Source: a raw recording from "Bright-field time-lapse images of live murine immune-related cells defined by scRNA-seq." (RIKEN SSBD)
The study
Single live mouse cells were filmed in bright field (Nikon Ti2-E, 20x objective), then isolated by an automated cell picker and profiled by single-cell RNA sequencing, which gave each cell its type. One set covers three cell lines (T cell, leukemia, hematopoietic progenitor), the other primary blood mononuclear cells.

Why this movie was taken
It is one of many recordings in a collection pairing live, label-free images with a sequencing-defined type; it was not chosen for any event. This cell was typed as the T cell line; the lines were apparently imaged as a mixture (inferred from the file name). Greyscale transmitted light, one focal plane, no reporter: brightness is optical contrast and depends on focus. 30 frames, 1 min apart, 0 to 29 min, none dropped or averaged. The field is a 32 x 32 µm crop, enlarged 4x (bicubic) to 0.08 µm per pixel, so true sampling is 0.32 µm; contrast is fixed. The crop appears re-centred on the cell in each frame (inferred), so travel cannot be read from position. No treatment or stimulus is recorded; medium, temperature and substrate are unknown.

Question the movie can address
What do the outline, size, internal texture and surface of this cell look like over 29 min, and do they change or stay the same?

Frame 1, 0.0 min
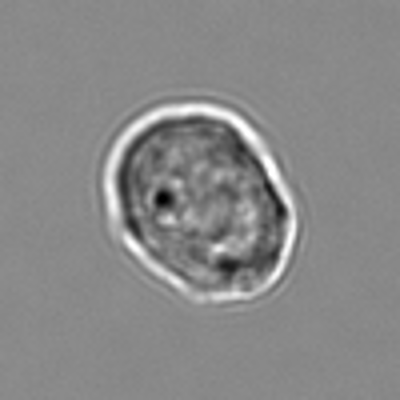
This cell belongs to a mouse T cell line: a lymphocyte that grows in suspension, with a large nucleus in a rather thin layer of cytoplasm. Beneath its plasma membrane, a cortex of actin and myosin sets the surface tension. Even cortical tension rounds a lymphocyte, whereas local actin growth or weakening of the membrane-cortex attachment lets it bulge, ruffle or polarise. No stimulus is recorded, so the movie probes the cell's baseline behaviour: whether its outline, volume and organelles hold steady or are remodelled over 29 min.

At the start the cell looks intact, with a sharp, continuous, refractile edge and a textured interior. It measures roughly 13 by 16 µm, large for a resting lymphocyte but plausible for a proliferating line. It is not a sphere: one end is broad, the other narrower, and the flanks between them are flattened, which suggests uneven cortical tension or mild polarity, though a single frame cannot tell whether it is moving. A compact dark body lies to one side, and another dense patch sits near the narrower end. They could be lipid droplets, vesicles or other granules; without a label their identity is open, and their darkness depends on focus. The nuclear boundary cannot be traced with confidence, and no blebs or long protrusions are visible.

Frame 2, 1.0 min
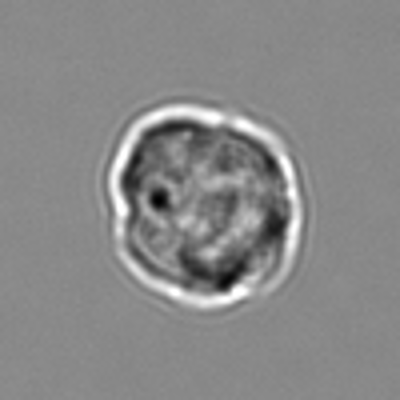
The cell is reshaping its surface within a minute, so the shape at the start was a passing one rather than a fixed polarity. The two flattened flanks have bulged outward by about 1 µm and the narrower end has broadened, giving a rounder but lobed outline. A notch now indents the membrane next to the compact dark body, and a shallower one marks the opposite shoulder. The projected area rises by about 6%, small beside the change in outline. Cytoplasm shifting between regions, perhaps with slight flattening of the cell, explains this more simply than swelling, which one focal plane cannot rule out.

Broad, smooth lobes separated by notches would arise if actomyosin pulls in some stretches of cortex while neighbouring stretches yield; whether they are blebs or actin-driven protrusions cannot be told here. A rolling cell could also change its outline, but the dark body keeps nearly the same place, which argues against a large roll. Near the formerly narrower end, dense material now forms a wider band inside a paler marginal lobe, possibly organelle-rich cytoplasm bordering a clearer bulge, although focus could contribute.

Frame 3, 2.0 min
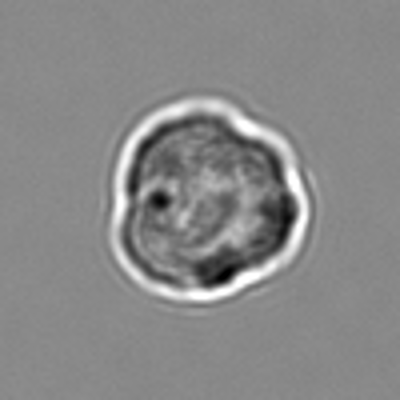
The cell keeps redistributing its surface: bulges and notches swap places within a minute, so its cortex is locally active without settling on a front and a rear. The notch beside the compact dark body has partly filled out, while the shallow one on the opposite shoulder has deepened. The pale marginal lobe has drawn in, leaving that stretch of membrane flat to slightly indented, and a neighbouring flank now bulges with dense material close to its edge.

A clear lobe lost within about a minute would fit a bleb whose cortex reassembled and contracted; blebs in other cells retract on this timescale. Actin-driven ruffling or a slight tilt remains possible. The dark body stays put, so the surface is moving more than this part of the interior. A pale arc now borders the dense patch on its inner side, perhaps the edge of the nucleus, but this is uncertain without a label. Overall size is little changed.

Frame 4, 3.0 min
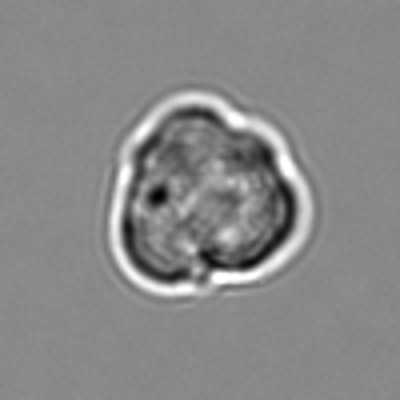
The cortex now pinches the cell more sharply, dividing its surface into several rounded lobes. The deepest change is at the flat stretch where the clear lobe had drawn in: a narrow cleft cuts roughly 2 µm inward, with lobes bulging on both sides. The opposite shoulder notch persists and sharpens, new indentations appear on two other flanks, and the notch beside the compact dark body has smoothed away. Local actomyosin contraction, pushing cytoplasm into softer neighbouring cortex, would probably produce this pattern; a membrane fold between two expanding lobes could look similar. Several notches at different sites fit one cytokinetic ring poorly.

The dense patches near the cleft and adjacent flank have thinned into a dark rim, so they were probably partly optical contrast from the curved edge, not only organelles. The pale inner arc has broken up, weakening its reading as a nuclear boundary. The dark body barely moves, and projected size stays similar, again favouring redistribution over swelling.

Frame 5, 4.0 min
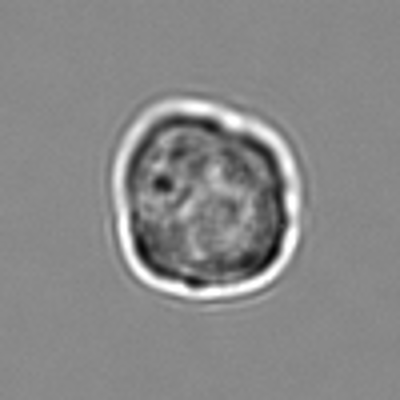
The cell's cortex has relaxed from the pinched state within a minute, so the deep cleft was a reversible fold or contraction rather than the start of division. The cleft has filled out to a small kink, and the lobes have merged into a rounder outline. The indentation on the flank above the dark body has smoothed away. The opposite shoulder notch remains but is shallower, making it the most persistent feature so far. A kink farther along that flank could be the earlier notch travelling or a new one.

Where the cleft was, a thin paler strip now lies between dense material and the membrane, recalling the clear lobe seen at 1 min. Cytoplasm probably pushed the yielding surface back out there, though a tilt or focus change could contribute. The compact dark body moves about 1.2 µm relative to the cell's centre, nearly 20° around it, while the granular texture elsewhere turns by only a few degrees. Re-centring cannot explain that, so the body was probably carried by local flow or transport. A smaller dark spot and short rod sharpen nearby. Projected size is similar or slightly smaller, giving no sign of swelling.

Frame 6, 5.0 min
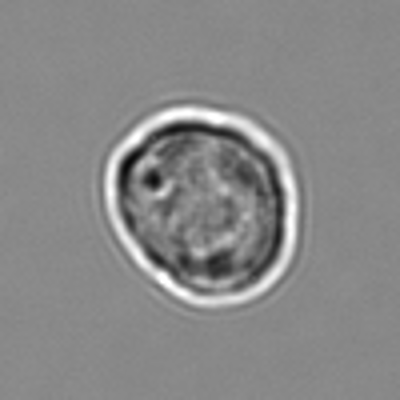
The cortex has let go of the opposite shoulder notch, its longest-lasting feature. It is now only a faint dip, so even that notch was transient. Contraction seems to be shifting around the surface: the flank below the dark body has flattened and ends in a small kink, perhaps the old cleft's remnant displaced sideways. A shallow dent has also formed above the dark body. The membrane beside that body bulges out by about 0.5 µm, and the body moves about 0.8 µm the same way relative to the cell's centre, keeping its distance from the edge. Cytoplasm probably carried it along.

Where the cleft had relaxed, the pale strip has widened into a clear margin, with two dense patches behind it. This resembles the 1 min lobe and fits renewed bulging of a soft cortex that organelles have not yet entered. The pale arc inside the patches has returned, modestly reviving its reading as a nuclear border. The small spot and rod have blurred, so focus or tilt also changed. Projected size is similar.

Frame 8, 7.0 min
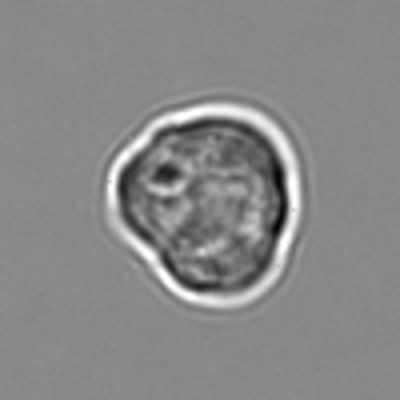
The cell pushed out a clear, bleb-like lobe and then largely reclaimed it in about two minutes. By 6 min the clear margin had become a crescent with a pale, step-like end, and dense material was banked behind it. This fits membrane bulging ahead of the organelle-rich cytoplasm. By 7 min granular cytoplasm occupies the lobe and the dense bank has dispersed. The lobe was thus filled rather than simply pulled back, probably as its cortex re-formed and contents flowed in, although tilt could mimic some of this. In other cells a cortex rebuilds inside a bleb and retracts it over 1-2 min [PMC4632591], which suits this pace.

Meanwhile the cortex drew in elsewhere: both flanks beside the lobe are now indented and a notch has formed above the dark body, leaving three broad lobes. Contraction there could have driven cytoplasm into the lobe. The dark body came close to the membrane at 6 min, then lay about 1 µm deeper, about 17° farther around the cell, and looked elongated. Re-centring cannot explain this change relative to the edge. The granular texture near the centre turned the same way by a similar angle, so some turning or rolling of the cell is likely in this minute. Projected size is similar.

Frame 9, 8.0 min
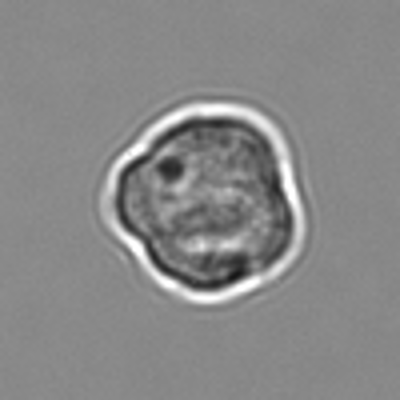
The cortex deepens its pinches around the cell, turning three broad lobes into about four. The notch above the dark body has sharpened as membrane drew in toward that body, and the indentation on the flank below it persists, so the lobe between them stands out more clearly.

On the far flank, the stretch drawn in at 7 min now bulges, while a dent has formed just above it. The neighbouring side of the recently refilled lobe has flattened, with dense material against it. This side-by-side exchange fits local actomyosin contraction pushing cytoplasm into softer cortex nearby, though a slight roll could shift a notch similarly.

The dark body is round again and has lost much of its pale border, so its elongation at 7 min was probably a focus or orientation effect. The pale inner band now lies nearly parallel to the flattened edge, but still does not establish a nuclear border. Projected size is unchanged.

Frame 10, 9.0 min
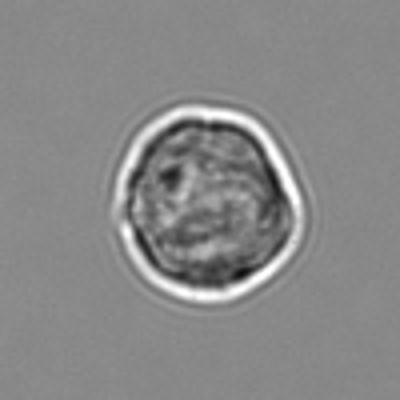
The cell has released most of its pinches within a minute, and its cortex has returned to a rounder, more evenly tensioned shape. The notches on either side of the lobe beside the dark body have smoothed out. That lobe has drawn in by roughly 1 µm while the membrane above it moved outward, so cytoplasm was probably pushed back into the neighbouring region. This is the second clear relaxation from a lobed state, after the one at 4 min.

Relaxation is not uniform. The far flank has straightened and ends in a blunt corner, where the dark rim turns inward and leaves a paler zone outside it. This could be a new bulge, with membrane lifted off the older cortex, or an overlapping fold. A small step also interrupts the edge of the former lobe.

The dark body has become wedge-shaped and less distinct, so tilt or focus has changed too, and some rolling may add to the rounding. Projected size is similar or slightly smaller.

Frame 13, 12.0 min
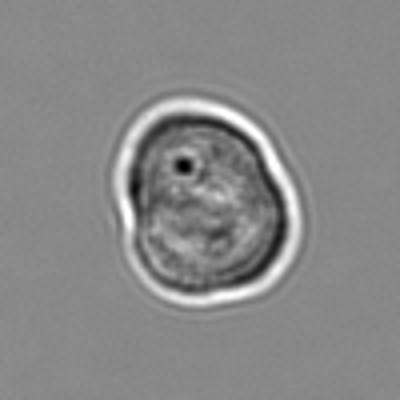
The cell does not settle after rounding up; its cortex starts another cycle of relaxation and pinching. By 10 min the blunt corner and the step had gone, leaving a smooth oval with one small notch on the far flank. At 11 min a broad lobe pushed out around the dark body, with dents on both sides of the cell's top and a flattened opposite end. By 12 min that lobe had merged into a rounded cap, and both flanks are now indented, more sharply below the dark body. This rounding therefore lasted only a minute or two.

The dark body neared the membrane at 10-11 min, then lay more than 1.5 µm deeper and about 25° farther around the cell, its largest one-minute move so far; cytoplasmic flow or rolling could do this. It is compact and round again, so its wedge shape at 9 min was probably a matter of focus or orientation. The paired indentations give a shallow waist, but with earlier notches so short-lived, this alone is weak evidence for division. Projected area is about 6% larger than in the rounded state, back near its value before rounding.

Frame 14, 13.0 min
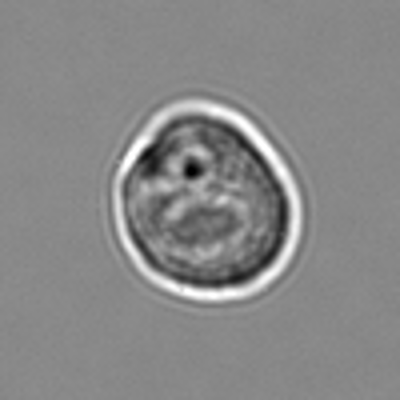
The cell has let go of its shallow waist within a minute, so those paired indentations were another passing cortical pinch, not the start of a cleavage furrow. The flank below the dark body, notched at 12 min, now bulges outward, while the shoulder just above it has drawn in. The opposite flank has straightened, leaving a pear shape that tapers toward the dark body. Contraction has probably moved to the end near that body, pushing cytoplasm toward the broader end. A rolling cell could also carry the notch upward, but the dark body shifted under 1 µm, which argues against a large roll.

A dense patch, about 2 µm across, now lies beneath the drawn-in shoulder. It may be the earlier dark rim thickening displaced, membrane folded inward, or gathered organelles. In the broad end, a greyer oval with a pale border has become clearer; it could be part of the nucleus, but it looks small for a whole lymphocyte nucleus. Projected size is similar or slightly smaller.

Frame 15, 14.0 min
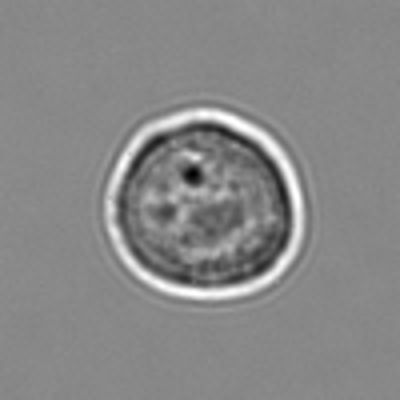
The cell relaxes again: its cortex evens out within a minute, and the pear-shaped taper toward the dark body gives way to a rounder outline. That end has drawn in by a little under 1 µm while the middle has widened on both sides, so cytoplasm probably moved sideways into the broader region. The drawn-in shoulder has become a smooth curve, and only two shallow flattenings remain, one on each side of the cell's tip.

The dense patch beneath that shoulder has gone, leaving an ordinary thin dark rim. Such rapid loss favours folded membrane or edge contrast over a stable cluster of organelles. The dark body keeps its place, but the rest of the interior does not: the greyer oval and the texture around it turn by about 15°. The cell's contents have therefore partly turned, with the dark body lying near the pivot or being left behind, and the change of outline may include some turning too.

The greyer oval persists through this turn with a less complete border, making it more likely a real internal structure, still unidentified. A smaller dark spot beside it is now distinct. Projected size is similar.

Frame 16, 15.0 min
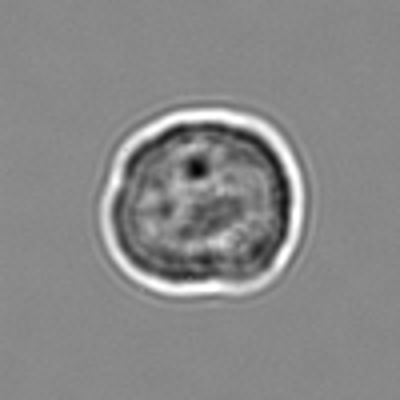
The cell's cortex has begun another round of pinching, again ending a rounded phase within about a minute. The flank below the dark body now carries a sharp notch, with a shallower dent above it, while the opposite shoulder has filled out and the cell's tip has broadened.

At the end farthest from the dark body, a small notch and a flattened stretch of membrane now bracket a low lobe. Its inner rim is faint, and two dense patches lie behind it, much as they lay behind the clear lobe at 5-6 min. This is probably an early bleb, with membrane yielding ahead of the organelle-rich cytoplasm, although a membrane fold or local tilt could look similar.

The dark body shifts only about 0.6 µm, and its smaller neighbour and the greyer oval keep their arrangement, so surface remodelling outpaces any rolling. The oval looks more elongated, but its identity remains open. Projected size is similar.

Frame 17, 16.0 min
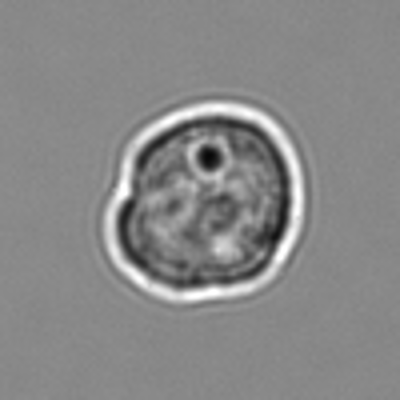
The cell's cortex tightens at one site while releasing at others, so this round of pinching becomes one-sided. The notch on the flank below the dark body has deepened and moved about 1 µm farther from the cell's tip. The membrane above it has drawn in, while the tip's flattenings and dents have smoothed into a taller dome. Contraction near the notch probably pushed cytoplasm toward the tip. The dark body moved about 1.3 µm toward the tip, opposite to the notch, so a simple roll fits poorly.

The low lobe at the far end has regained a dark rim, and the two dense patches behind it have dispersed or merged with the neighbouring edge. This resembles the filling at 7 min and supports a short-lived bleb, although focus also changed: the dark body now has a complete pale ring. The greyer oval looks rounder and patchier, so its elongation at 15 min was not a lasting shape. Projected size is similar, and a notch on one flank only gives no evidence of division.

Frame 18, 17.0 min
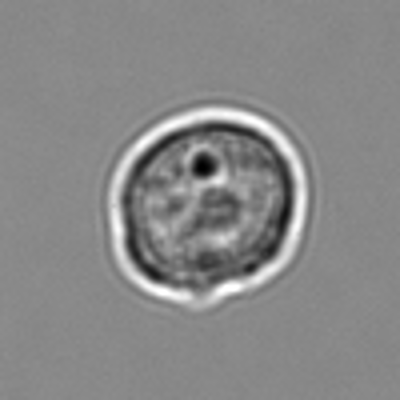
The cell has released the one-sided pinch within a minute, and its cortex now yields at a smaller site instead. The notch on the flank below the dark body has filled out by about 0.5 µm, while the lobe beneath it has drawn in by a similar amount, leaving only a faint dip. Cytoplasm has probably shifted back toward the formerly pinched stretch.

At the far end, the cell has pushed out a small, blunt point beside a notch, about 2 µm wide and under 1 µm tall. The dark rim is interrupted there, and a dense patch has appeared behind it. A small bleb at a weak or detached stretch of cortex would fit, as would a short ruffle or a fold between two lobes.

The dark body moves about 0.8 µm relative to the cell's centre, back the way it came in the previous minute, while the texture around it hardly turns. Re-centring or rotation would not do this, so the body was probably carried by local flow as the tip relaxed. The greyer oval looks darker and broader, perhaps from focus. Projected size is similar.

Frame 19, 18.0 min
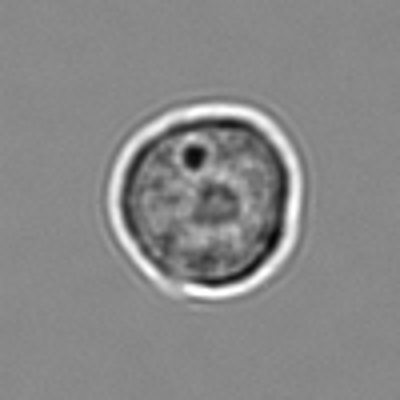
The cell has taken back the small blunt point within a minute, while its cortex has relaxed beside it. The notch next to the point has filled out into a smooth curve with a continuous dark rim, and the lobe on the other side has drawn in by roughly 1 µm, leaving a straight flank. A small step with a faint rim remains between them, about 1.5 µm from the old point. Cytoplasm probably moved from the contracting flank into the yielding stretch. The step could be the point's remnant displaced sideways, the seam of a membrane fold, or a new weak site, so a bleb is no longer clearly the best reading.

The dark body moves about 1 µm and now lies slightly nearer the membrane, while the greyer oval moves less. That difference suggests internal flow or tilt, not only re-centring. The oval's patchier, flatter-bottomed look may be focus. Projected size is similar or slightly smaller, with no sign of division.

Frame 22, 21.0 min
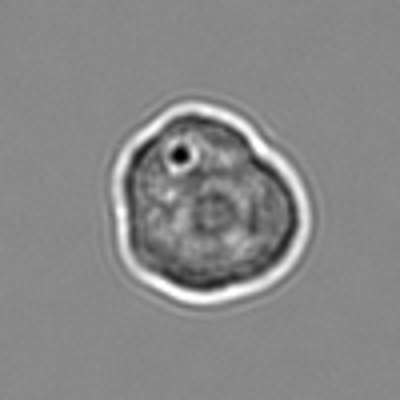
The cell keeps cycling through cortical pinches, and over the last two minutes it probably also turned as a unit. At 19 min the step had almost smoothed away, while the flank across the cell from it straightened into a blunt corner. By 20 min the corner had gone and the membrane pinched in just above it. With a dent beside the dark body, this notch set off a broad cap, as if local contraction had squeezed cytoplasm toward the tip.

By 21 min the notch had opened but persisted. Between 20 and 21 min the notch, the dark body and the granular texture all shifted the same way around the cell by roughly 10°, which fits a small rotation better than new contractions; from 19 min the dark body and texture turned about 17°. This is opposite to the dark body's drift up to 16 min, so it is now moving back. Some earlier "travelling" notches may also reflect turning. Real reshaping continues, however, with shallow new dents on the flank below the dark body and at the far end.

The central greyer oval became clearly ring-like at 19 min and is now about 3-4 µm across. It could be a large nucleolus, common in proliferating lymphoid cells, but this is a guess. Projected size is similar.

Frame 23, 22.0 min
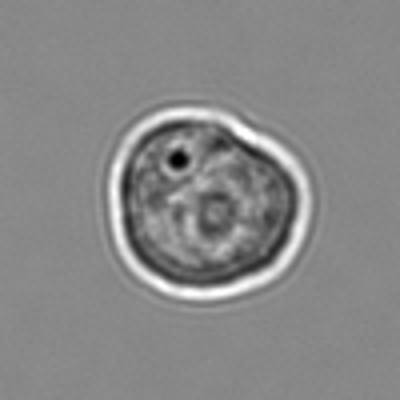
The cell relaxes most of its cortex again but keeps one pinch, so tension is evening out around the surface except at a single site. The dent beside the dark body has eased outward by about 0.4 µm, and the shallow dents on the flank below it and at the far end have smoothed away. The tip has drawn in by about 0.6 µm, so cytoplasm probably moved sideways into the yielding flank.

The persistent notch has advanced about 1.3 µm along the edge toward the dark body's side of the cell, roughly 11°. The dark body and the texture around it turned about 5° the same way, so the slow rotation continues and carries part of this advance. The notch still gained about 0.5 µm on the dark body: contraction probably shifted along the cortex, or the fold's far side filled out. A dense patch has appeared beneath the notch, perhaps folded membrane, as at 13 min.

The central ring has sharpened around a paler core, roughly 3 µm across. Its persistence supports a real structure, but focus probably sharpened it, and a nucleolus remains a guess. Projected size is similar.

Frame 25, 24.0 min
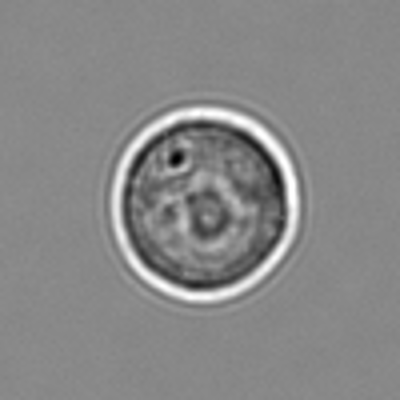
The cell releases its last pinch and becomes nearly circular, the roundest outline so far, as cortical tension evens out almost everywhere. By 23 min the notch had opened into a straight stretch, but the tip near the dark body formed a blunt corner and the flank beside it flattened, so the cell passed through an angular stage. By 24 min these had smoothed away and the broad far flank had drawn in by roughly 1 µm. Projected size is slightly smaller, which could mean the cell became taller as it rounded rather than lost volume.

The dense patch vanished as the notch opened, supporting folded membrane over organelles. One blunt corner remains on the far flank, with a faint rim and a paler zone inside it, perhaps a yielding patch of cortex or a local tilt.

The dark body barely moves, so a large roll is unlikely; its smaller, slanted look suggests a focus change. The central ring persists within a paler surround. This fits a nucleolus inside a nucleus, but the boundary is still uncertain.

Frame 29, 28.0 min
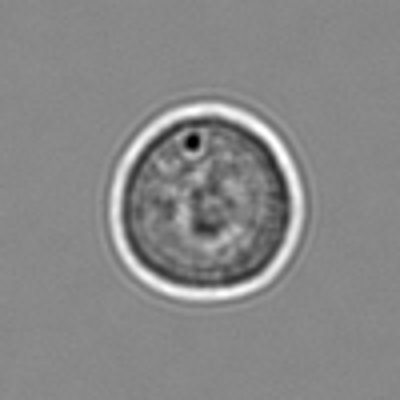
The cell stays nearly round for four minutes, so cortical tension now remains fairly even instead of swinging into another deep pinch. The cortex is not still: the far-flank corner smooths away by 25 min, a blunt corner forms lower on that flank at 27 min and softens by 28 min, and shallow flattenings appear beside the tip. These could be weaker versions of the same contractions. Projected size is similar, and why the cell became calmer is unknown.

The rounded cell still turns. Between 26 and 28 min the dark body moves about 25° around the cell and roughly 0.7 µm closer to the membrane, while the central ring and the texture around it, near the centre and farther out, turn the same way by about 17°. Rotation of the cell or of its contents therefore accounts for most of the body's move, reversing the slow turn of the minutes before. The remaining part, mostly between 26 and 27 min, may be cytoplasmic flow, organelle transport or tilt; an outline this round cannot show whether the cortex turned too. The ring becomes angular and broken, with a dense patch at its base, perhaps from focus or tilt, making the nucleolus reading less secure.

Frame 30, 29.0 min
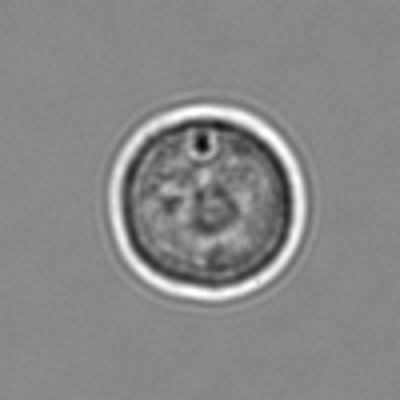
The cell stays nearly round, with its cortex still making only small, local adjustments. The far end has flattened on one side and now meets its neighbouring flank at a low, blunt corner, while the membrane over the dark body has drawn in slightly. Weak, uneven cortical contraction could produce both, and neither is a deep pinch.

The dark body moves another 0.7 µm along the edge, about 8° around the cell, and keeps its distance from the membrane. The dark patch to its side, the central ring and the texture around them turn the same way by about 7°, so the body is now simply carried along as the cell, or its contents, turns. Its stretched look and its pale surround, now open toward the membrane, may come from focus or overlap with the rim.

The central ring is more continuous again and its dense base has thinned, so the break at 28 min was not lasting damage; a nucleolus remains a guess. Over 29 min the cell went from repeated, reversible lobing to a calmer round state, without division, a lasting front or clear swelling.

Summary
This lymphocyte's shape depends on its actomyosin cortex: even tension rounds it, while local contraction pinches one stretch and probably pushes cytoplasm into softer neighbouring cortex. From 0 to about 22 min the cell repeatedly lobed and relaxed. Notches came and went, mostly within one to a few minutes: a cleft about 2 µm deep at 3 min had nearly gone by 4 min, and a shallow waist at 12 min was lost by 13 min. At 5-7 min a clear margin bulged, then filled with granular cytoplasm, as in a bleb whose cortex re-forms. A blunt point at 17 min was taken back by 18 min. After an angular stage at 23 min, the cell became nearly circular and stayed so from 24 to 29 min, with only small corners and flattenings. The contents also turned back and forth within the image plane, by about 15-30° at a time, clearest at 13-14 min and from 19 min on. The cell neither divided nor kept a front. Cortical contraction is inferred, since nothing was labelled; turning explains part of some notch movements, and folds and focus remain partial alternatives.

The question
Partly answered. The outline changed clearly: uneven at 0 min, lobed at 3 and 8 min, pear-shaped at 13 min, nearly round from 24 min. The surface stayed continuous, with transient notches and one or more probable blebs (5-7 min), but no long protrusions. Projected area stayed within about 6% of its mean with no trend, and the cell was about 15-16 µm across including the bright edge at 29 min; one focal plane cannot give volume. The interior stayed granular, with a compact dark body throughout and a central greyer structure clearest from 13 min. Finer texture changes are uncertain because focus and tilt also varied. One cell cannot show what is typical of this T cell line.

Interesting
1. The cortex calmed after about 23 min: unevenness of the outline fell from 2-9% of its radius to 2% or less. The cell may have recovered from handling, lost substrate contact, or responded to cooling or light. Calming is certain for these minutes, its cause and permanence unknown. Of two other cells typed as this line, one kept reshaping for all 29 min, and another rounded for several minutes and then bulged again, so this may be only a lull. Longer recordings with controlled temperature and light, a myosin reporter and a contractility inhibitor would test this.

2. The dark body did not travel one way. It moved almost 90° around the cell by 16 min, came back about 40° by 26 min, then went forward again about 35° by 29 min, ending nearer the membrane. From 19 min the surrounding texture turned with it in both directions, so rotation of the cell or its contents explains most of the late movement. Several earlier steps, such as those at 4 and 16 min, happened while the texture hardly turned, so local flow or transport fits those better. Displacement and reversal are certain, mechanisms not. Lipid-droplet and lysosome dyes, a nuclear marker, surface beads and 3D tracking, with and without microtubule disruption, would separate these.

3. A central ring about 3-4 µm across, clear from 19 min, probably continues the greyer oval of 13-18 min. It turned with the surrounding texture, as part of the cell's interior should. A large nucleolus would suit a proliferating cell and, if confirmed, argue against mitosis. Confidence is low; DNA and nucleolar stains with a focal series would test it.

